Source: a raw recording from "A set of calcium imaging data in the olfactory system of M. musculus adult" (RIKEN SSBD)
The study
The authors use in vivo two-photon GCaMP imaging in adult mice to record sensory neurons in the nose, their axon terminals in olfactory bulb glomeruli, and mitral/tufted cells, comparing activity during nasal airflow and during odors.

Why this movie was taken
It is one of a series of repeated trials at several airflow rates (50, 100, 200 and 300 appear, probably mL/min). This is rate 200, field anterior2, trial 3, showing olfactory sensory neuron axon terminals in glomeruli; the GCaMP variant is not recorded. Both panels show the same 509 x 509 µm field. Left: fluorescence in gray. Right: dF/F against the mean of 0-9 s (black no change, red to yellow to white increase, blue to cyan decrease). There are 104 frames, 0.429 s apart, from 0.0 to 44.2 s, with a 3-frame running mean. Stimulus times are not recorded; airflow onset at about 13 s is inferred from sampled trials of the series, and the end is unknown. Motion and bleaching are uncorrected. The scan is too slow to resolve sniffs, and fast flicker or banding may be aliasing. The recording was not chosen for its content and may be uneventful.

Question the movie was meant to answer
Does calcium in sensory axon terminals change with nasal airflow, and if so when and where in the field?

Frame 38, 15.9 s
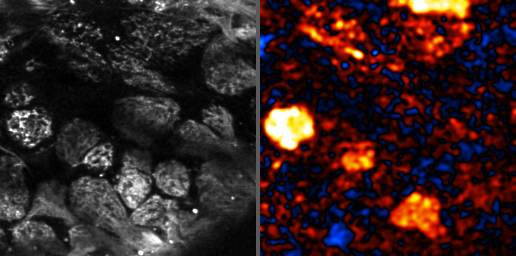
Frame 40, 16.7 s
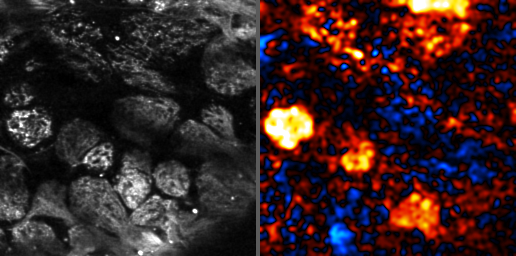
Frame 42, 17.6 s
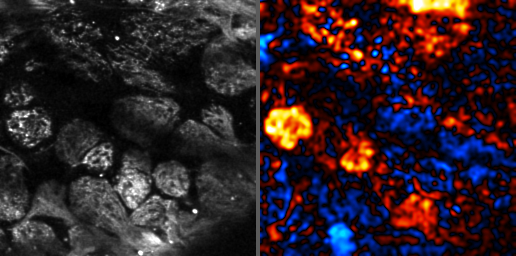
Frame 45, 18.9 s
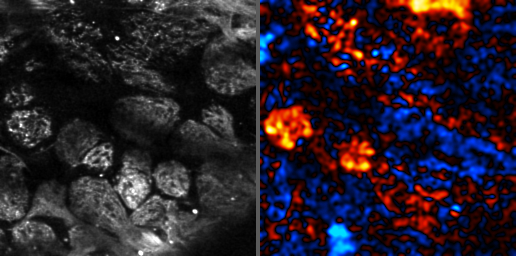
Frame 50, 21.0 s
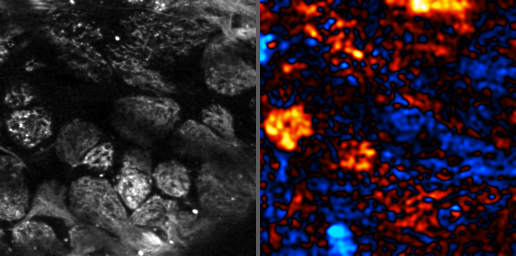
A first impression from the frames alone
One whole glomerulus loses terminal signal during airflow, with a delayed onset and very slow recovery. Seen: a compact decrease appears at 15.4 s, about 1.7 s after the first responders. It deepens to roughly 16-18% over the whole outline, holds through the responder plateau, starts easing near 25.7 s and reaches baseline only around 33 s, with a small late overshoot. The notes record the same decrease in other trials and only a few tenths of a micron of sideways shift. Established: sensory axons carry tonic calcium and are subject to presynaptic GABA-B and D2 inhibition. Inference: airflow may lower tonic input to this receptor channel, or periglomerular cells driven by active channels may suppress its terminals. The lag and the recovery of about 8 s suit slow modulation better than a simple drop in firing. An airflow-locked focus change is not excluded.

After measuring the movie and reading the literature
One smell-nerve glomerulus dims whenever nasal air flows
In all six trials examined from one imaging field, blowing air through a mouse's nose dimmed one cluster of smell-nerve endings by about a fifth to two fifths while others brightened; the dimming began and ended a little later than the brightening, and its cause was not tested.

Nothing here tests cause: there is no calcium-insensitive marker, no-airflow trial, drug or soma recording. What can be tested is whether the dimming is there, and it is.

The visible part of a 63 um structure at the bottom edge loses 21.8% of its fluorescence at 17.6-24 s, against a pre-stimulus SD of 1.3%. The same glomerulus dims in 6 of 6 trials: -19% (rate 50), -25% (100), -22, -27 and -30% (200), -42% (300). In each it is deeper than every one of about 1,500 matched patches, and the surrounding ring changes only 0 to -4.5%. All trials share one field, probably one animal. A second patch, at the left edge, also dims in 6 of 6.

The running mean blurs timing by about half a second and cannot make a local decrease lasting over 10 s. The dF/F display and clipped black level affect its size, not its presence. Sideways motion cannot either: an imposed 1-pixel shift changes the signal by at most 3.6%, and measured shifts are under half a pixel.

Dimming starts 1.9-2.6 s after the left responder in five trials and 1.1 s after it at rate 300. Recovery is also later than that responder in 6 of 6, by 1.1-2.8 s, though against another responder it is later in only 5 of 6. The first reader's lag and slow recovery therefore stand; the late overshoot does not repeat.

Two biological accounts remain close. I lean to reduced tonic drive in the nose (about 40%): the glomerulus stays dim where one visible responder is silent and another has adapted. Presynaptic inhibition (about 30%) is favored by the lag at both ends and by depth following the left responder across trials (r = -0.94), though this falls to -0.73 without the 300 trial. Inhibition from outside the field cannot be excluded.

Focus change is the main artefact (about 10%). A model trained on other glomeruli predicts between-trial differences in this one (r = 0.84, error 10.7%), but does not predict the airflow dip; the unexplained dip is about twice that error in five trials. This is evidence against focus, not exclusion. Blood absorption fits the slowness but not the sharp outline.

The source paper could not be opened. The nearest paper opened, PMC6768483, reports mild group suppression of dorsal sensory-axon glomeruli to air pressure changes. What is left is one glomerulus dipping reproducibly, with measured timing: a new case of a known kind.

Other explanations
1) Presynaptic GABA-B/D2 suppression (the first reader's idea), about 30%.
For: later onset in 6/6 and later recovery than R in 6/6; depth correlates with R.
Against: D persists when R2 is silent and R has adapted; the correlation rests largely on one trial. Inhibition from glomeruli outside the field cannot be excluded. Untested: no antagonist.

2) Axial focus change, about 10%.
For: airflow-locked, no red channel, D at the frame edge; the largest in-plane shift is in 300_3.
Against: a linear focus model fitted to other glomeruli predicts +0.5, -5.6, -7.6, +1.9, -5.2, +15.6% for D against observed -19 to -45%. Positive control: leaving one trial out, the same kind of model predicts D's between-trial baseline differences with r = 0.84 over 30 overlapping trial pairs, RMS error 10.7%. The unexplained dip is therefore about twice the model's error in five trials and more at 300: evidence against, not exclusion. The model explains only 4-41% of the stimulus change in the tiles, and in four trials it predicts a change of D in the wrong direction or under 6%.

3) Hemodynamic absorption, about 5%.
For: slow onset and recovery; field-wide dips of 2-11% in several trials.
Against: sharp glomerular outline, ring 0 to -4.5%; no dark vessel seen widening across D (by eye).

4) Bleaching, lateral drift, noise, saturation: excluded by recovery, imposed shifts, patch statistics and sham.

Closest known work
NEAREST: PMC6768483 (passages opened). OMP-Cre GCaMP6f sensory-axon glomeruli, clean air and vacuum at set flows. Same: same terminals and an odorless flow or pressure stimulus; the Fig. 6 caption says the dorsal bulb 'only shows mild response suppression'. Differs: group z-scores. Left as new: a single identified glomerulus that dips reproducibly in 6 of 6 trials, with its lag and recovery.

PMC13116878 (passages opened): awake basal glomerular calcium driven by endogenous and airflow-evoked sensory firing, permitting graded decreases ('Inhibited-glomeruli'). Differs: long time scale, and nostril plugging lowers activity, the opposite sign.

PMC7335155 (passages opened): inhibitory odor responses are more easily detected in sensory-axon glomeruli than in somata; GABA-B/D2 discussed. Differs: odors.

PMC11908152 (passages opened): odor-suppressed glomeruli, but mitral/tufted dendrites.

PMC7378796 (passages opened): sniff-locked sensory input; no sustained suppression in the passages read.

PMC9352350 (searched for suppression): nothing relevant returned.

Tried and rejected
- My earlier reading that recovery begins exactly with the responders' fall is withdrawn: 20% crossings show D recovering after R in 6 of 6 trials. Exponential start-time fits were unstable (taus 3-15 s, bounds hit) and also placed D's start after R's.
- Noise, drift, saturation: rejected.
- Focus: the model passes its positive control only moderately (r 0.84, error 10.7%) and does not predict the dip; not excluded.
- Strict dose dependence: rejected; single trials at 50, 100 and 300, and only 300 stands out.
- Late overshoot: not reproducible.
- 'Only one region': weakened by L, 6 of 6. L's early onset in 200_2 (12.3 s) precedes the stimulus and reflects drift there.
- A 2.5 SD onset test gave false early onsets in two trials.
- Resting coupling: before airflow, D's fluctuations follow the non-responding field (r 0.38-0.88) and show no consistent sign with R (-0.12 to 0.57), so no resting inhibition of D by R is visible.

